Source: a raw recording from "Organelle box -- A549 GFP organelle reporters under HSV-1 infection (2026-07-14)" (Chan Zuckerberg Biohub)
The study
Live A549 human lung adenocarcinoma cells, each well carrying one GFP-tagged organelle marker (six in the experiment), are left uninfected or given mCherry-tagged herpes simplex virus 1 (HSV-1) at MOI 3 and imaged every 3 h on a spinning-disk confocal.

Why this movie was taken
It is one of 32 infected fields (wells C4, D4) for GFP-tagged MAP1LC3B, a marker for autophagosomes; 18 uninfected fields (A4, B4) are the controls. The collection records organelle reporters with and without infection; this field was not chosen for what it shows. Panels: top left, GFP-MAP1LC3B, maximum projection that may not span the cells' whole depth; top right, label-free phase, one plane; bottom left, the virus's mCherry, which marks infected cells, one plane; bottom right, Hoechst (DNA), one plane. Six frames at 0, 3, 6, 9, 12 and 15 h after virus was added; 0.351 µm per pixel. Fluorescence is reduced in size, with gamma 0.7 and fixed contrast; the brightest parts can saturate. Bleaching, drift and focus are uncorrected. Cells can move, divide or detach unseen between frames, and fields of one well may overlap.

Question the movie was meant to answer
Do the GFP-MAP1LC3B signal, the cells' shape, the viral mCherry and the nuclear DNA stain change over 15 h after virus is added, and if so when, where and in which cells?

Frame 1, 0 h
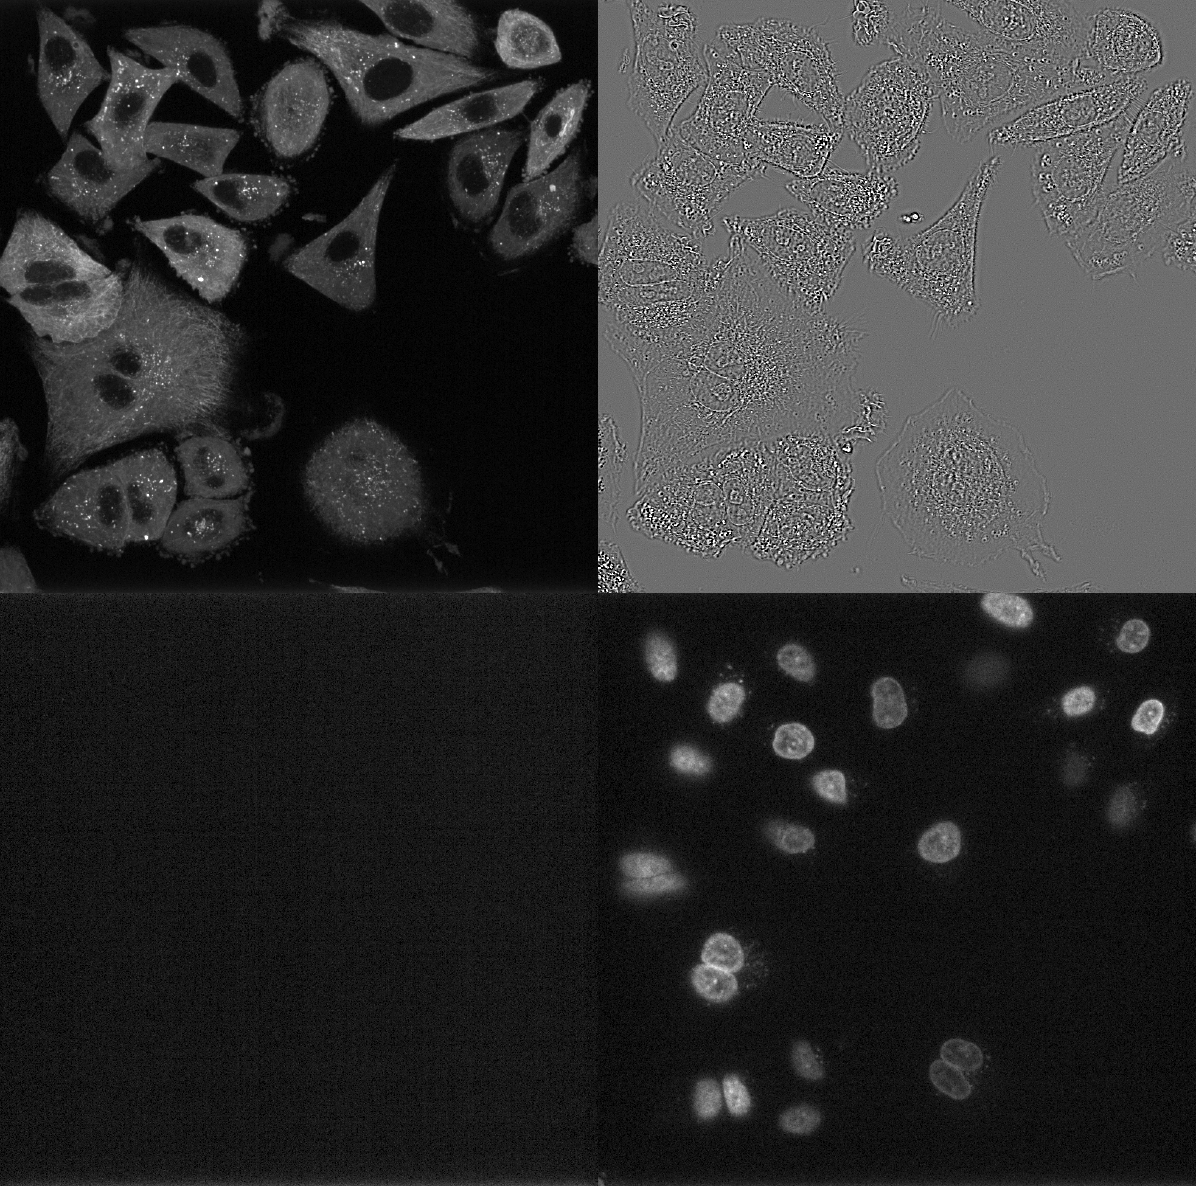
These A549 cells are at their starting point: well spread, running some basal autophagy, and not yet making detectable viral protein. LC3B normally sits free in the cytosol until it is conjugated to lipid on a growing autophagosome, which then fuses with a lysosome. GFP-MAP1LC3B is accordingly mostly diffuse, with bright puncta in many cells, often clustered beside the nucleus, and the nuclei are dark. The puncta are probably autophagosomes, though some could be aggregates, and their number alone cannot separate faster formation from slower clearance. Puncta and expression differ between cells, so each cell is its own best baseline. Fine fibres in the large binucleate cell may be LC3B along microtubules.

HSV-1 is known to deliver its genome into the nucleus, express genes in a cascade and build replication compartments that push host chromatin aside. Its ICP34.5 protein binds Beclin 1 and restrains autophagy, while infection stress can provoke it; the experiment can show how that balance affects LC3B.

The mCherry panel holds only background, as expected before viral expression; it does not show whether particles have bound. Hoechst shows smooth, oval nuclei with textured chromatin, several paired within one cell, and phase shows flat cells with open space around them.

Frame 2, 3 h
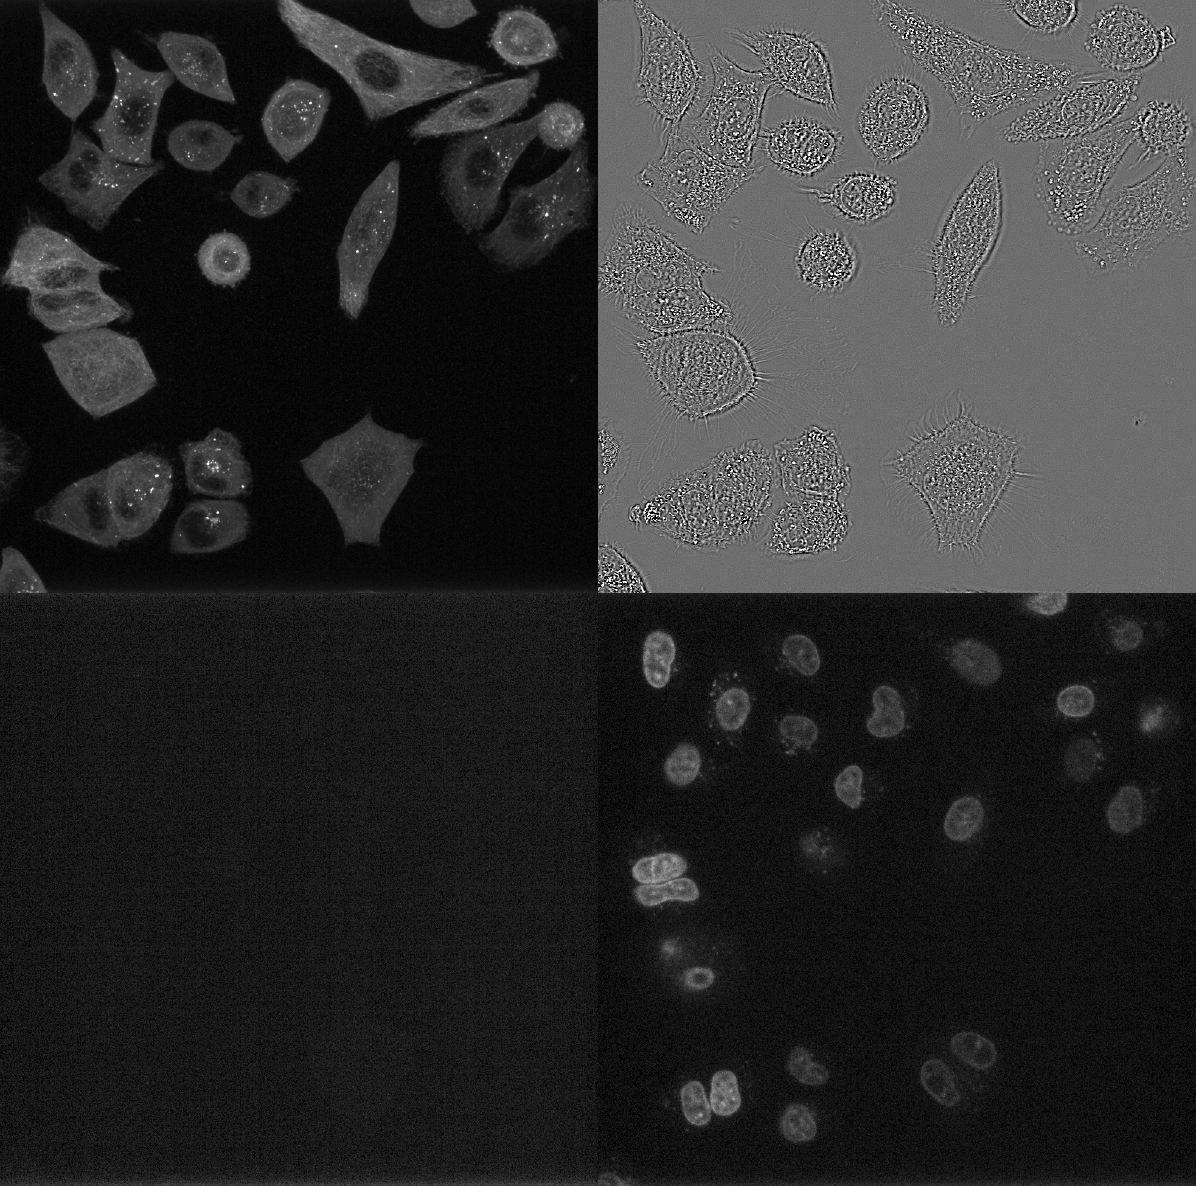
The cells are pulling in their edges just as the first trace of viral protein appears. mCherry is barely above background in the isolated binucleate cell, possibly in one rounded cell, and undetectable elsewhere. The cell-covered area has dropped from about 44% to 32% of the field. The large binucleate cell has shrunk to a compact polygon, leaving fine retraction fibres across its former footprint, where old adhesions still hold. The isolated binucleate cell has drawn in to a few corners, and one cell in the middle has rounded up around a still visible nuclear outline, so it is probably not in mitosis. Two other infected fields also contract, whereas two uninfected fields spread over the same 3 h, so exposure to virus is the likely cause, unless the controls were handled differently.

LC3B puncta respond unevenly. They have largely faded in both large binucleate cells, yet persist as bright perinuclear clusters in the small lower pair. Puncta also become sparser in the uninfected fields, though less steeply, so not all of the loss need be viral. Fewer puncta could mean less formation or faster clearance, and thicker cells can hide both puncta and dark nuclei in projection.

Host chromatin may already be starting to shift: in many nuclei the Hoechst edge is brighter relative to the interior than at 0 h, a change absent from the uninfected fields, although sharper focus may add to it. One nucleus in the contracted large cell looks small and ring-like, possibly because it is partly out of focus.

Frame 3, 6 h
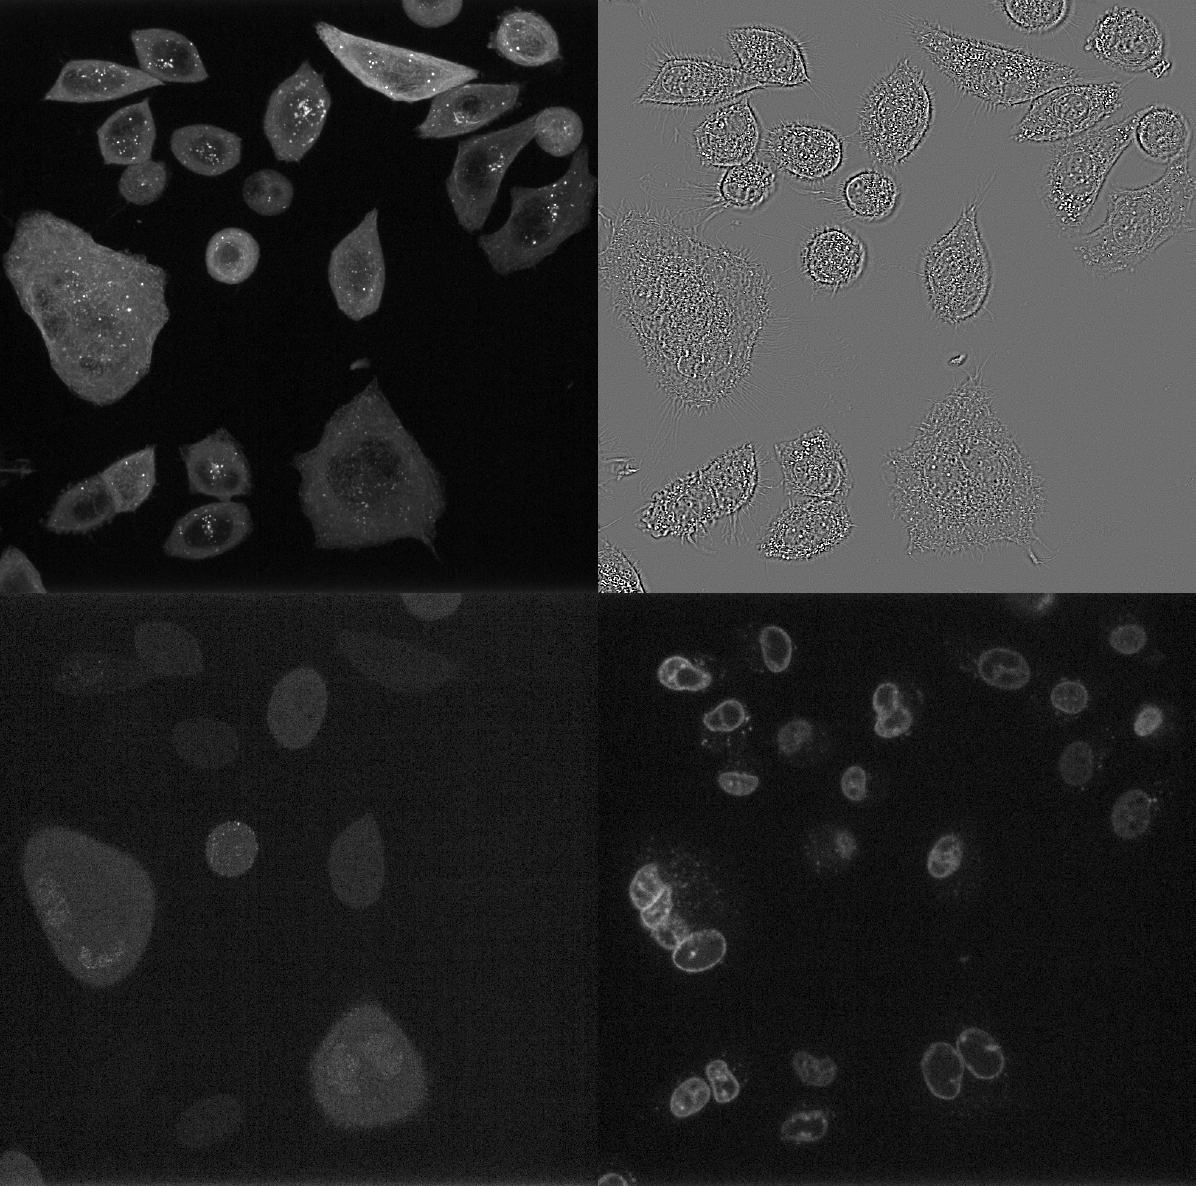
Viral protein is now accumulating and infected nuclei are being reorganised. mCherry becomes detectable in about half the cells, and its granular patches lie over nuclei in the largest. Many nuclei now have a bright Hoechst rim around a dim interior, clearest in the isolated binucleate cell, as expected if replication compartments push chromatin outward. Some nuclei without visible mCherry are also changing, so the reporter may lag; the upper-right group is least altered.

The large binucleate cell and the pair above it now appear as one continuous cytoplasm with about four clustered nuclei and no internal border. They have probably fused, as HSV-1 entry glycoproteins can drive, though overlap is possible.

The isolated binucleate cell has spread again, so the 3 h contraction was reversible, not a steady progression. LC3B puncta return in both large cells and increase in several upper cells, so their earlier fading may partly reflect contraction. Infection has not abolished puncta, but slower clearance could also raise their number.

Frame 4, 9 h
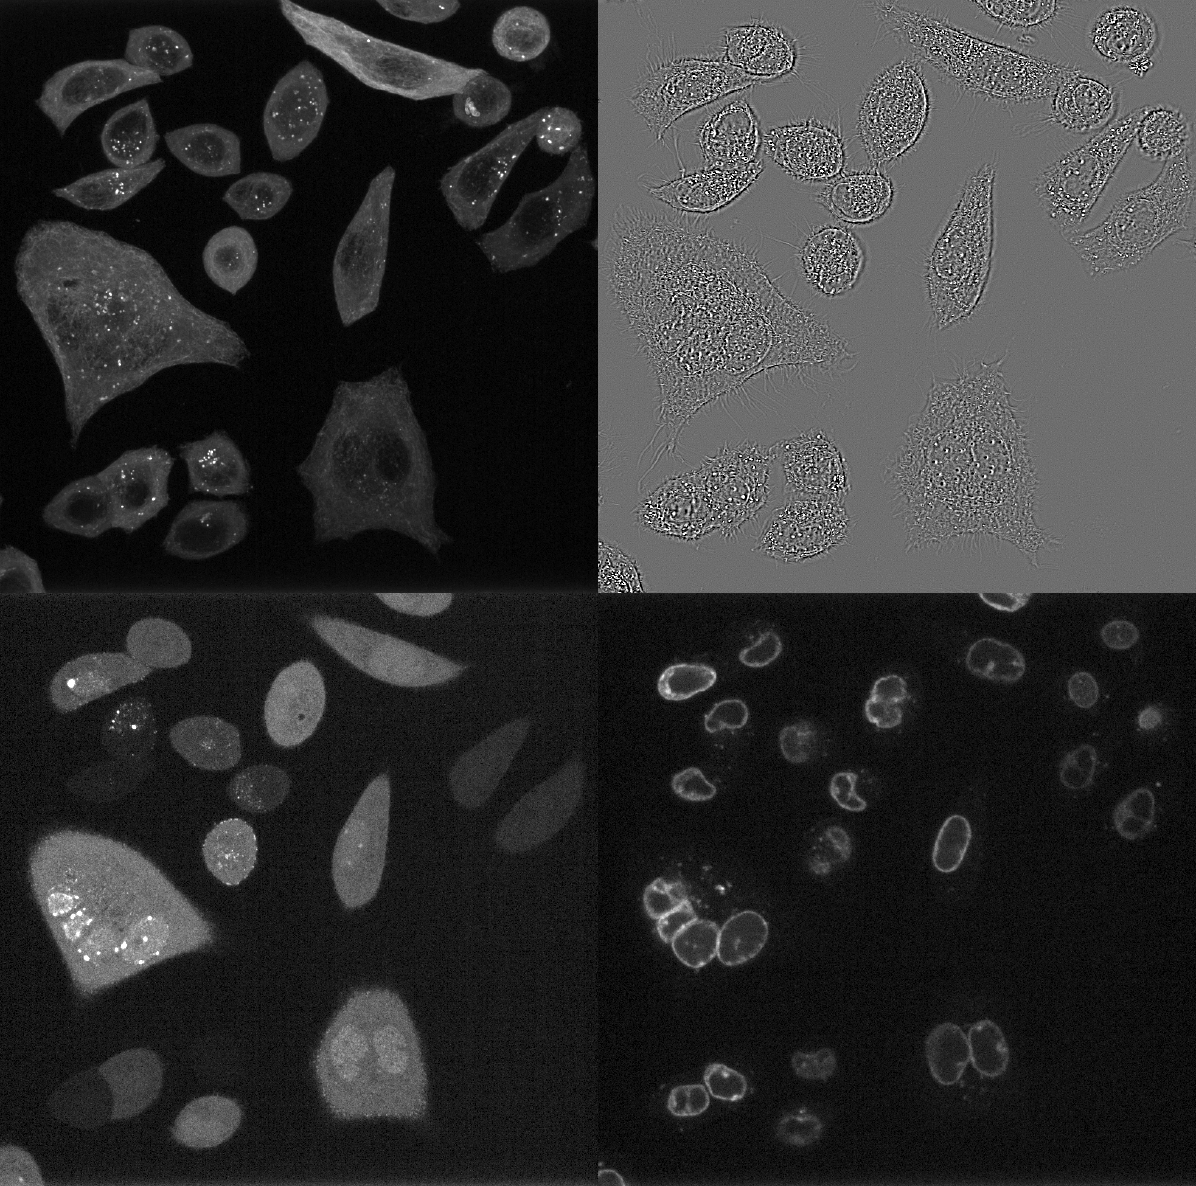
Viral protein synthesis is now rising steeply and reaching most cells, though not in step: mCherry fills the long upper cell, which was barely positive at 6 h, and first appears in the spread right-hand pair and, as a bare trace, in the small lower cell, while three rounded upper-right cells remain negative. In the fused giant cell, which is also spreading, mCherry fills the shared cytoplasm evenly, concentrates in nuclei and forms bright foci on and between them. If the tag is on a structural protein, these may be assembly sites or protein clusters; the edge dots in the small round cell could be particles.

Replication compartments are probably enlarging: the teardrop cell's textured nucleus has become a smooth oval with a thin Hoechst rim. Rounding is not a one-way response, because two small cells have respread while one at upper right has rounded.

LC3B does not follow viral load simply. Puncta cluster near the giant cell's nuclei but are sparse in the strongly infected binucleate cell. In two mCherry-negative rounded cells LC3B has gathered into large bright bodies; one of these cells was almost wholly diffuse at 6 h, and its punctate signal has risen about fivefold. These could be autophagosomes made under stress, stalled ones, or aggregates. The giant cell's LC3B and viral foci overlap no more than chance predicts, giving no sign that autophagosomes are engulfing the viral foci.

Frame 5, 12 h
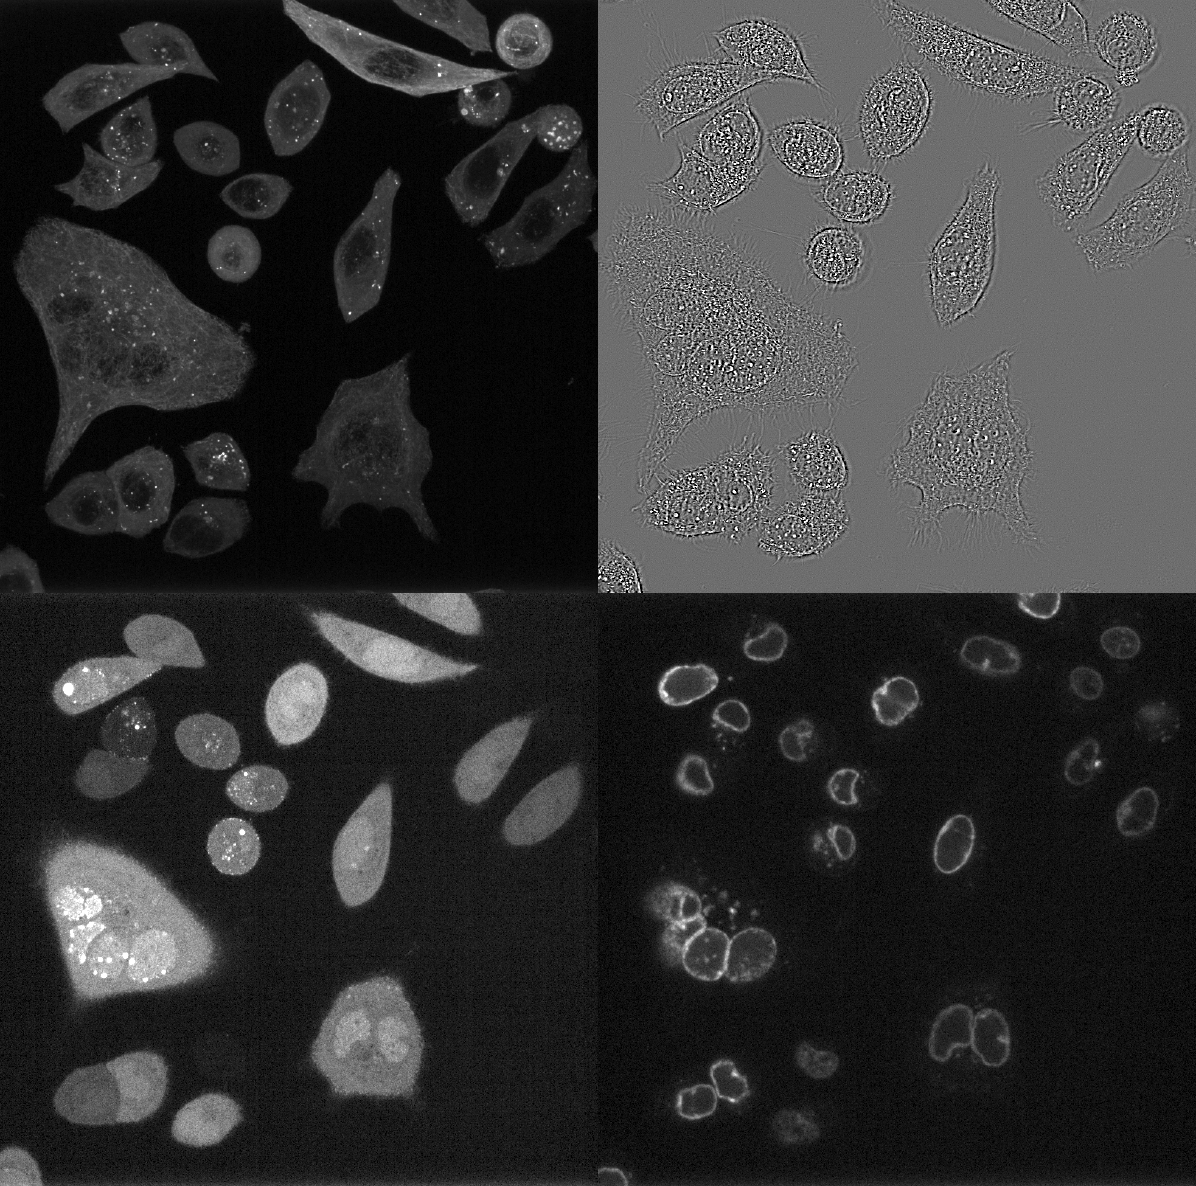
Infection is moving into its late phase: viral protein keeps accumulating, the lagging cells catch up, and more of it enters nuclei. The right-hand pair, faint at 9 h, is now clearly mCherry-positive, and the long and oval upper cells show nuclei brighter than their cytoplasm. In the giant cell, which is still spreading, coarse foci enlarge in the clustered nuclei, probably capsid assembly sites if the tag is on a capsid protein. Dots along the border between two upper-left cells could be particles at a contact.

The lower pair keeps a sharp step in mCherry, so its membranes still separate the two cytoplasms, unlike the giant cell's. Chromatin remains at the nuclear rim, and one nucleus of the isolated binucleate cell has become deeply indented.

The diffuse LC3B pool is shrinking: since 6 h it has dimmed by about a quarter across the field, with little change in two uninfected fields, so bleaching is an unlikely explanation. HSV-1 is known to degrade host mRNA and shut down host transcription (PMC7925104), so lost synthesis could explain it. Summed puncta signal also falls from 9 h in about two thirds of the mCherry-positive cells. In the giant cell the puncta are dimmer but still cluster beside the nuclei, and they stay bright in the nearly negative small lower cell and in rounded upper-right cells. A smaller LC3B supply, viral restraint of autophagy or faster clearance would each fit. Most cells remain attached, without visible lysis.

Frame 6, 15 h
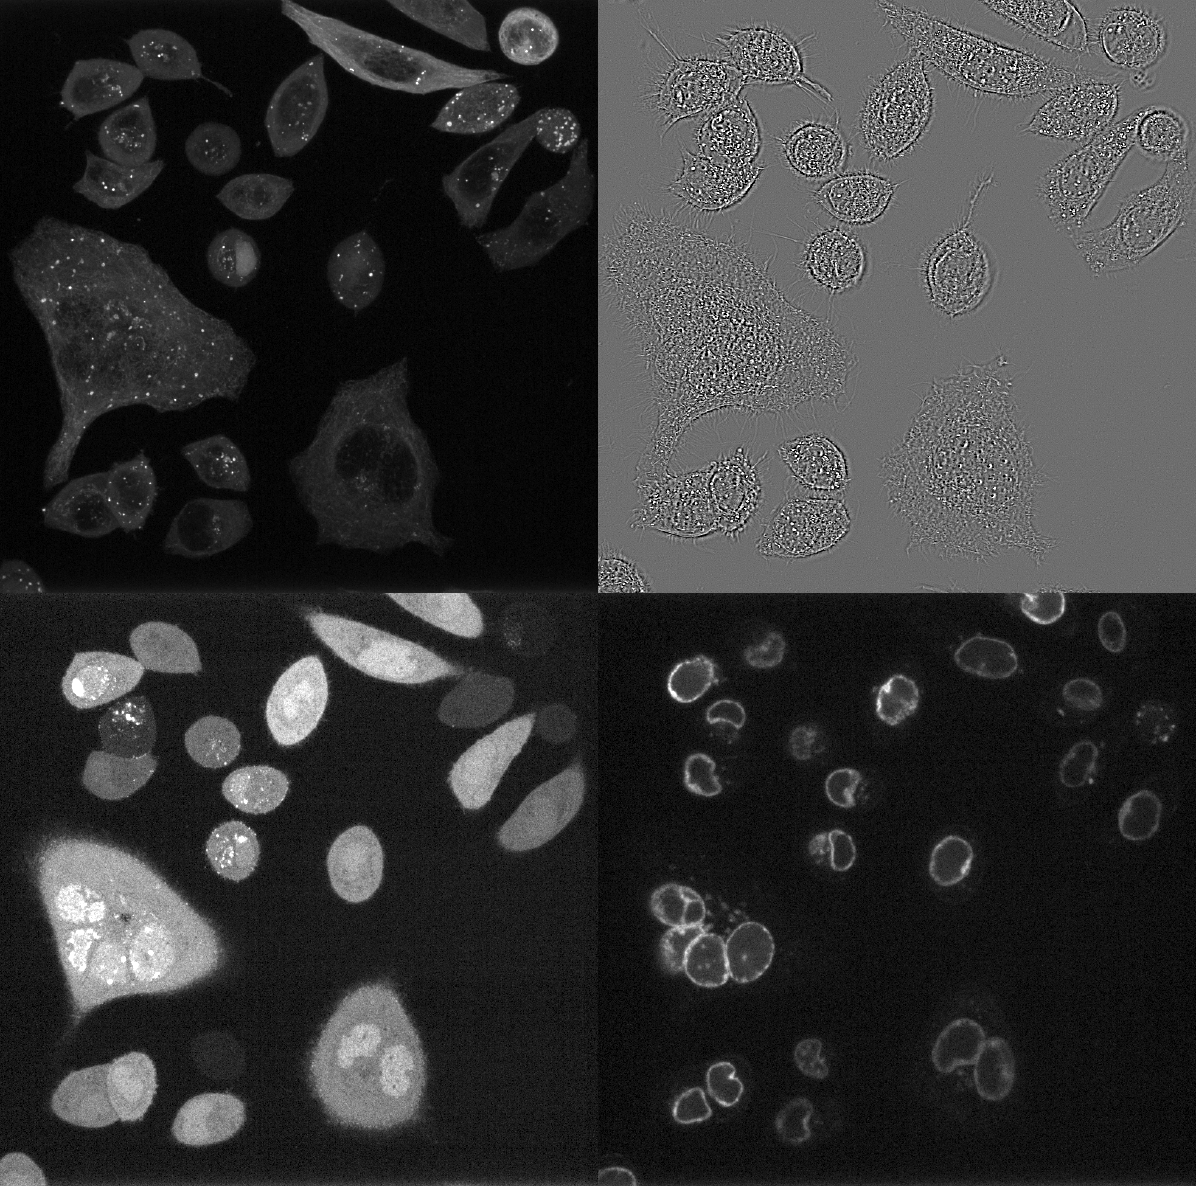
Infection is continuing into its late phase without visible lysis: viral protein rises further, and the last cells begin to express it. All three upper-right laggards, one of which has respread, are now mCherry-positive, and the small lower cell, a bare trace before, is brighter; they still carry bright LC3B. In the giant and isolated binucleate cells, nuclear mCherry stands out strongly; small foci beside the giant cell's nuclei could be capsids heading for envelopment, if a capsid protein is tagged. Hoechst rims persist.

The diffuse LC3B pool falls again, by about a fifth since 12 h, in most mCherry-positive cells, as expected if the cell is no longer replacing it. Puncta diverge. They brighten in the giant cell, where they are spread somewhat more evenly, and clusters near nuclei strengthen in two upper-left cells, but they fade further in the lower oval cell. Late autophagy or stalled clearance could sustain puncta while the free pool shrinks.

In one small round cell, diffuse LC3B has moved into the nucleus: the bright patch lies wholly inside the Hoechst rim, where the signal was dark at 12 h, and the cytoplasm has dimmed. A cell in another infected field does the same. This is not autophagosome signal; free GFP-LC3B has probably entered through altered transport or a weakened nuclear envelope.

The teardrop cell has retracted to an oval trailing a thin process, probably through weakened adhesion, while the isolated binucleate cell stays spread. Two uninfected fields instead have filled in with flat, dividing cells, so the failure to spread is very probably viral.

